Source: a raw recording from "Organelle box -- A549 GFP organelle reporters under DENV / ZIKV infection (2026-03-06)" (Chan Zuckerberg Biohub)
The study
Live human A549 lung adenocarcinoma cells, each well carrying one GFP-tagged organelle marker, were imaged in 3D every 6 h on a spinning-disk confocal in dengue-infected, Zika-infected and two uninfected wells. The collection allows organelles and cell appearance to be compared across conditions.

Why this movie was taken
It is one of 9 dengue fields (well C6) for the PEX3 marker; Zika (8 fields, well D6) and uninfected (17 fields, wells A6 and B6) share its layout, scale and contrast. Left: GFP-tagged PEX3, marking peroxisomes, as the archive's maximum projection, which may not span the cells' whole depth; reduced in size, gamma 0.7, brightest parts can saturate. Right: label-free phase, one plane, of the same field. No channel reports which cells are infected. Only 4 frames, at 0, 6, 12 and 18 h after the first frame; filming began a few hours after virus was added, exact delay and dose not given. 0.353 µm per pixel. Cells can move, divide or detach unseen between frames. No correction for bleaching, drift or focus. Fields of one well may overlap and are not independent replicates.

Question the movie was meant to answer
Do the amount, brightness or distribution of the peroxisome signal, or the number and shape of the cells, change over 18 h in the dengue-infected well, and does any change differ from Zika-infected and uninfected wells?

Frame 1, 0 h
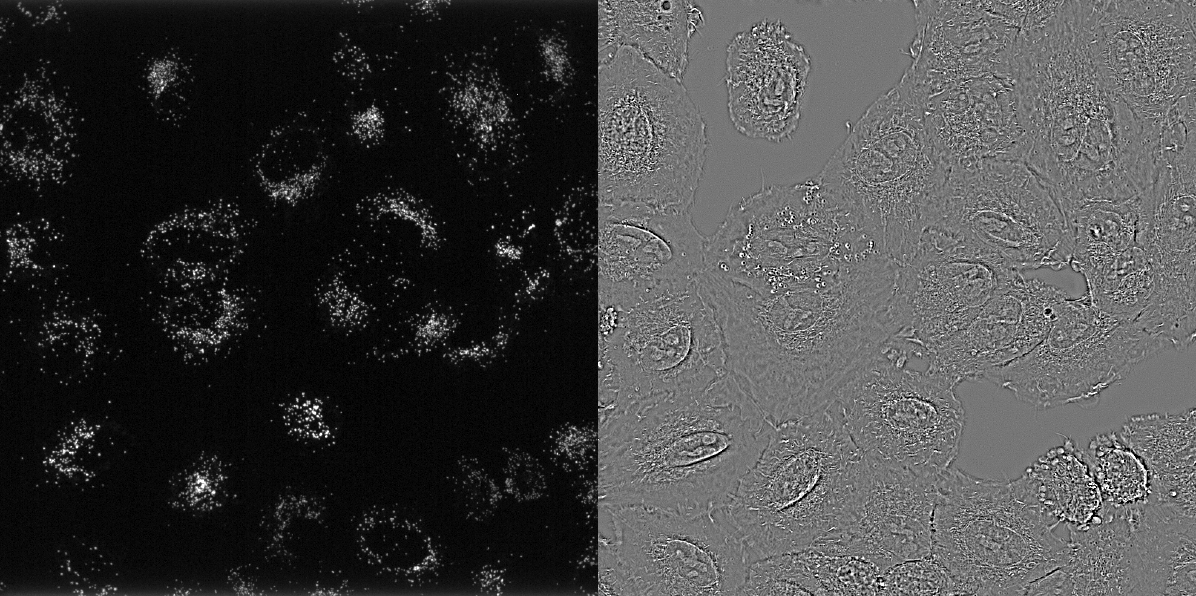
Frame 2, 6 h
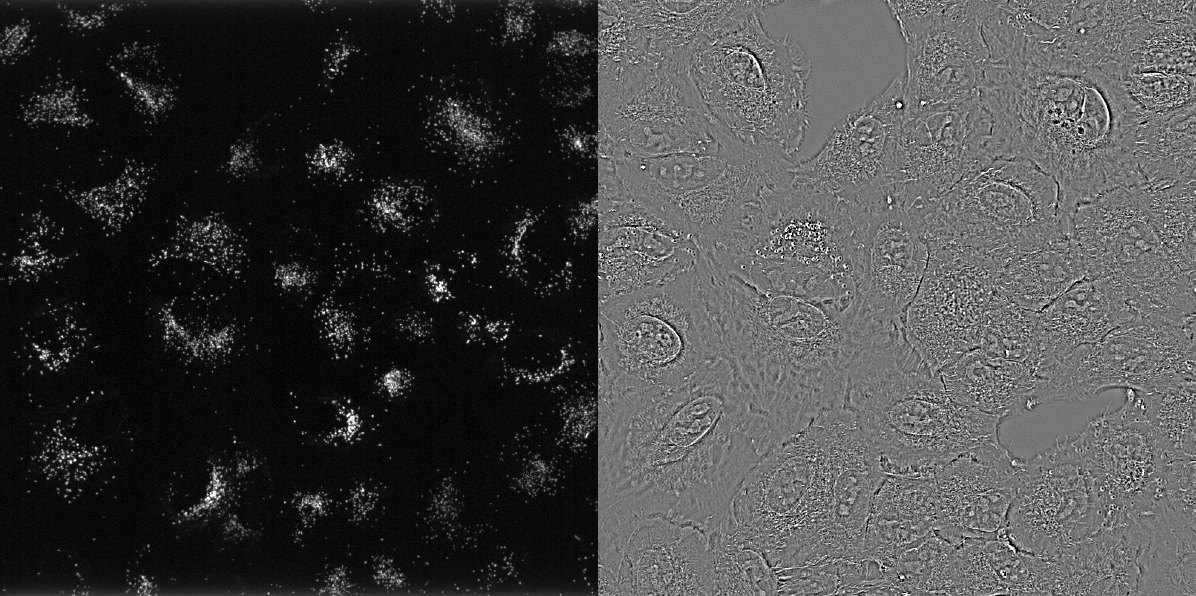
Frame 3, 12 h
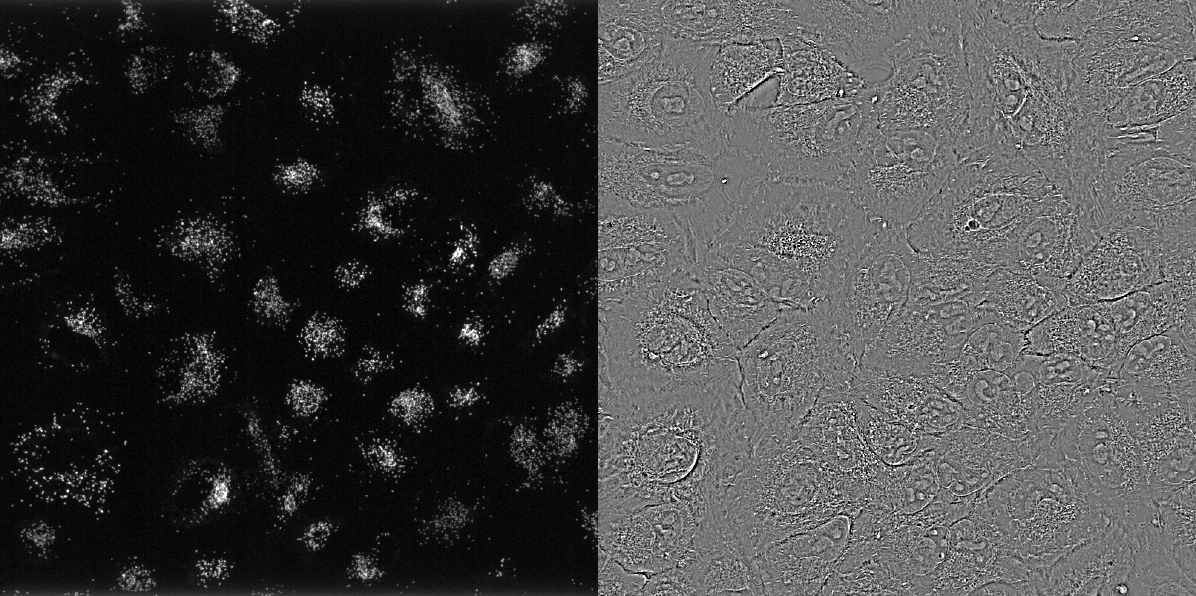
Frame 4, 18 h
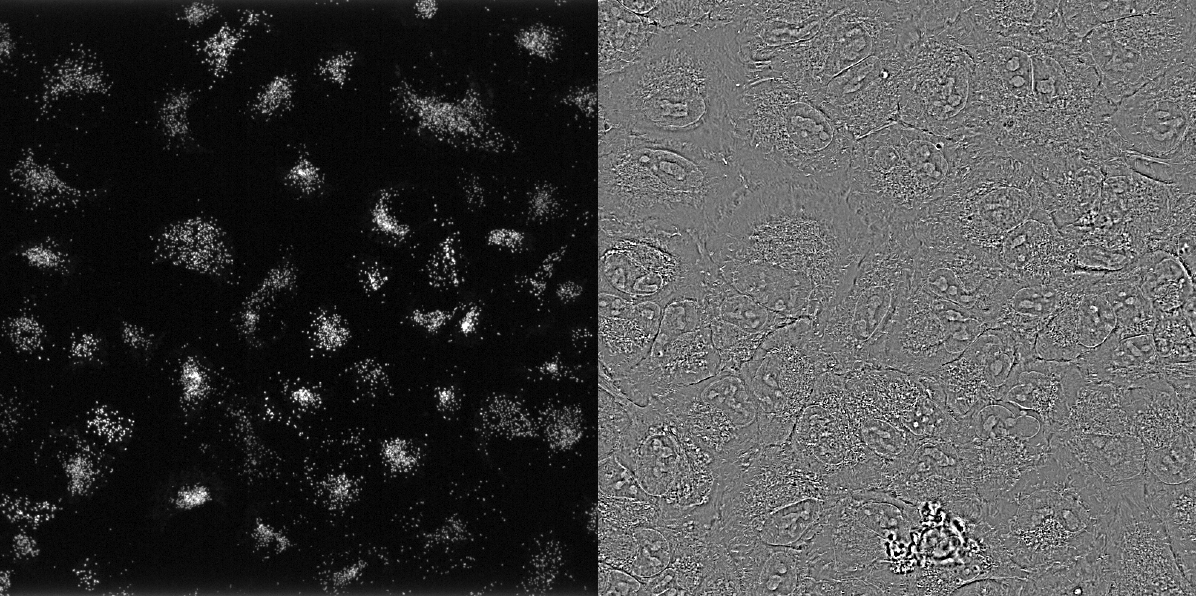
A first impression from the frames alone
Peroxisome clusters tighten around one side of the nucleus without losing PEX3 signal. Seen: broad rings and crescents at 0 h give way to compact clusters (about 7 to 5 µm radius in the notes), while signal per cluster stays level. The notes record tightening by about a third in both dengue fields, one of which did not gain clusters, and less or none in the Zika and uninfected fields. Inference: cells may shift their microtubule transport toward the centrosome, or lose peripheral tethering. Infection could do this before any peroxisome loss. Crowding, cell thickening and the cluster-separation method remain strong alternatives, and both dengue fields share one well.

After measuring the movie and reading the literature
Peroxisomes gather beside the nucleus in dengue well
In three fields of one dengue-treated well, peroxisomes went over 18 hours from loose rings around the nucleus to a smaller patch on one side of it (9 of 12 cells followed in one field became both tighter and more one-sided), but no infection marker, second dengue well or matched control cells show that the virus caused it.

What is missing comes first. No channel marks infected cells, all dengue fields share one well, control cells were not matched one by one, my marking was not blinded, and cell thickness is unknown. Cause is therefore open.

What is seen is a real rearrangement. At the start, peroxisomes in the dengue well form rings and crescents around nuclei; at 18 h many cells hold them in a smaller patch on one side. In dengue_7, 10 of 12 matched cells tightened, 11 of 12 became more one-sided and 9 of 12 did both, with summed GFP unchanged. Across all marked cells, cluster radius fell 23, 38 and 34% in three dengue fields, 25% in one Zika field, and 7 and 11% (not significant) in two uninfected fields. One-sidedness rose to 0.73-0.77 in dengue. Zika rose little, one uninfected field stayed flat and the other rose to 0.66. Distance to the nucleus hardly changed in dengue: the spots gather to one side rather than move closer. A pair statistic without hand marks agrees.

Several measurements weaken a simple story. Local spot density did not rise, fine-scale automatic clusters and autocorrelation did not tighten, and resolved spots fell by about a third, so clusters are smaller partly because fewer spots are resolved. GFP per cell fell 18-24% in two dengue fields. Once spacing is included, Zika tightens almost as much as dengue (-0.22±0.08 against -0.29±0.07), so only the one-sidedness separates them. With spot number included, the dengue term shrinks to -0.10±0.04. Neighbours came closer in dengue_3 and dengue_5; only dengue_7 kept its spacing.

The maximum projection could have produced part of this: if cells thicken, spots stack, clusters shrink in two dimensions and spots merge. Stacking alone would not readily turn a ring into a one-sided patch. Focus drift finds no support in spot width, phase sharpness or substrate debris.

My leading inference, at about 35%, is that dengue infection contributes, perhaps because flaviviruses concentrate ER beside the nucleus, reportedly without microtubules or actin (PMC10754076). Well differences and crowding or thickening are each about 25%. The reader's transport and tethering ideas are untested, and phase texture gave no sign that other organelles gather.

The record reports no result. Flavivirus papers I opened report fewer peroxisomes, not repositioning, in the passages read. What is left as new is the peroxisome case of a known perinuclear rearrangement. It needs independent dengue wells with viral antigen, comparing positive and negative neighbours in 3D, plus ER and centrosome markers.

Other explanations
1) Well or culture difference unrelated to virus (seeding, recovery, spreading state at the start): about 25%. For: one dengue well, lower starting one-sidedness in two dengue fields. Against: endpoints also differ modestly (7.0, 6.1, 5.8 against 7.1, 7.7 µm).

2) Crowding, or thickening of cells seen through a maximum projection: about 25%. For: spacing predicts radius (0.38±0.07); dengue_3, dengue_5 and Zika all became closer spaced; a thicker cell stacks spots, which shrinks the projected cluster and merges spots. Against: dengue_7 spacing is steady, and the pair of effects remains after the spacing term. Thickness was not measured.

3) Fewer peroxisomes per cell, or smaller cells after division: about 10%. For: fewer resolved spots at similar local density; flaviviruses are reported to lower peroxisome number. Against: summed GFP steady in matched cells; Zika loses as many spots without a significant one-sidedness gain.

4) Focus, z-range, bleaching, selection or marking bias: about 5%. Isolated spot width (0.29-0.37 µm), phase sharpness and substrate debris show no matching drift. Loss of low peripheral spots from the projection is not excluded.

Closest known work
Nearest, PMC10754076 (opened, passages): ZIKV/flavivirus concentrates host ER in perinuclear main replication compartments, independently of microtubules and actin. Same: material converging beside the nucleus in living infected cells. Differs: ER, not peroxisomes; the passages found do not mention peroxisomes. Left as new: the same kind of rearrangement for peroxisomes in a dengue-treated well, cause unproven.

PMC8699624 (opened, passages): ZIKV viroplasm associated with centrosome and Golgi organising centre; not peroxisomes.

PMC6678468 (opened, passages): ZIKV lowers peroxisome number in fetal astrocytes and U251 cells; fixed cells (U251 at 48 h), number rather than position.

PMC8874546 (opened, passages): ZIKV capsid lowers peroxisome abundance in A549 at 72 h and cites loss in DENV, ZIKV and WNV infection; abundance, not position.

PMC5888202 (not opened, abstract): MIRO1 and microtubule motors move peroxisomes; no virus.

PMC10177070 (not opened, abstract): RSV matrix protein causes perinuclear mitochondrial clustering; other virus and organelle.

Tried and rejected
Automatic cluster separation: scale-dependent, nothing consistent at 6 px. Autocorrelation half-width and neighbours within 5 µm: no clear tightening. Closer approach to the nucleus: not seen in dengue. Concentration of phase texture: not seen. Focus or spot-size drift: no matching trend. Crowding as sole cause: rejected for dengue_7 only. Dengue-specific tightening: rejected, Zika is similar after adjustment. Matched cells in controls: not done. Cell thickness: not measurable from one phase plane and a projection.

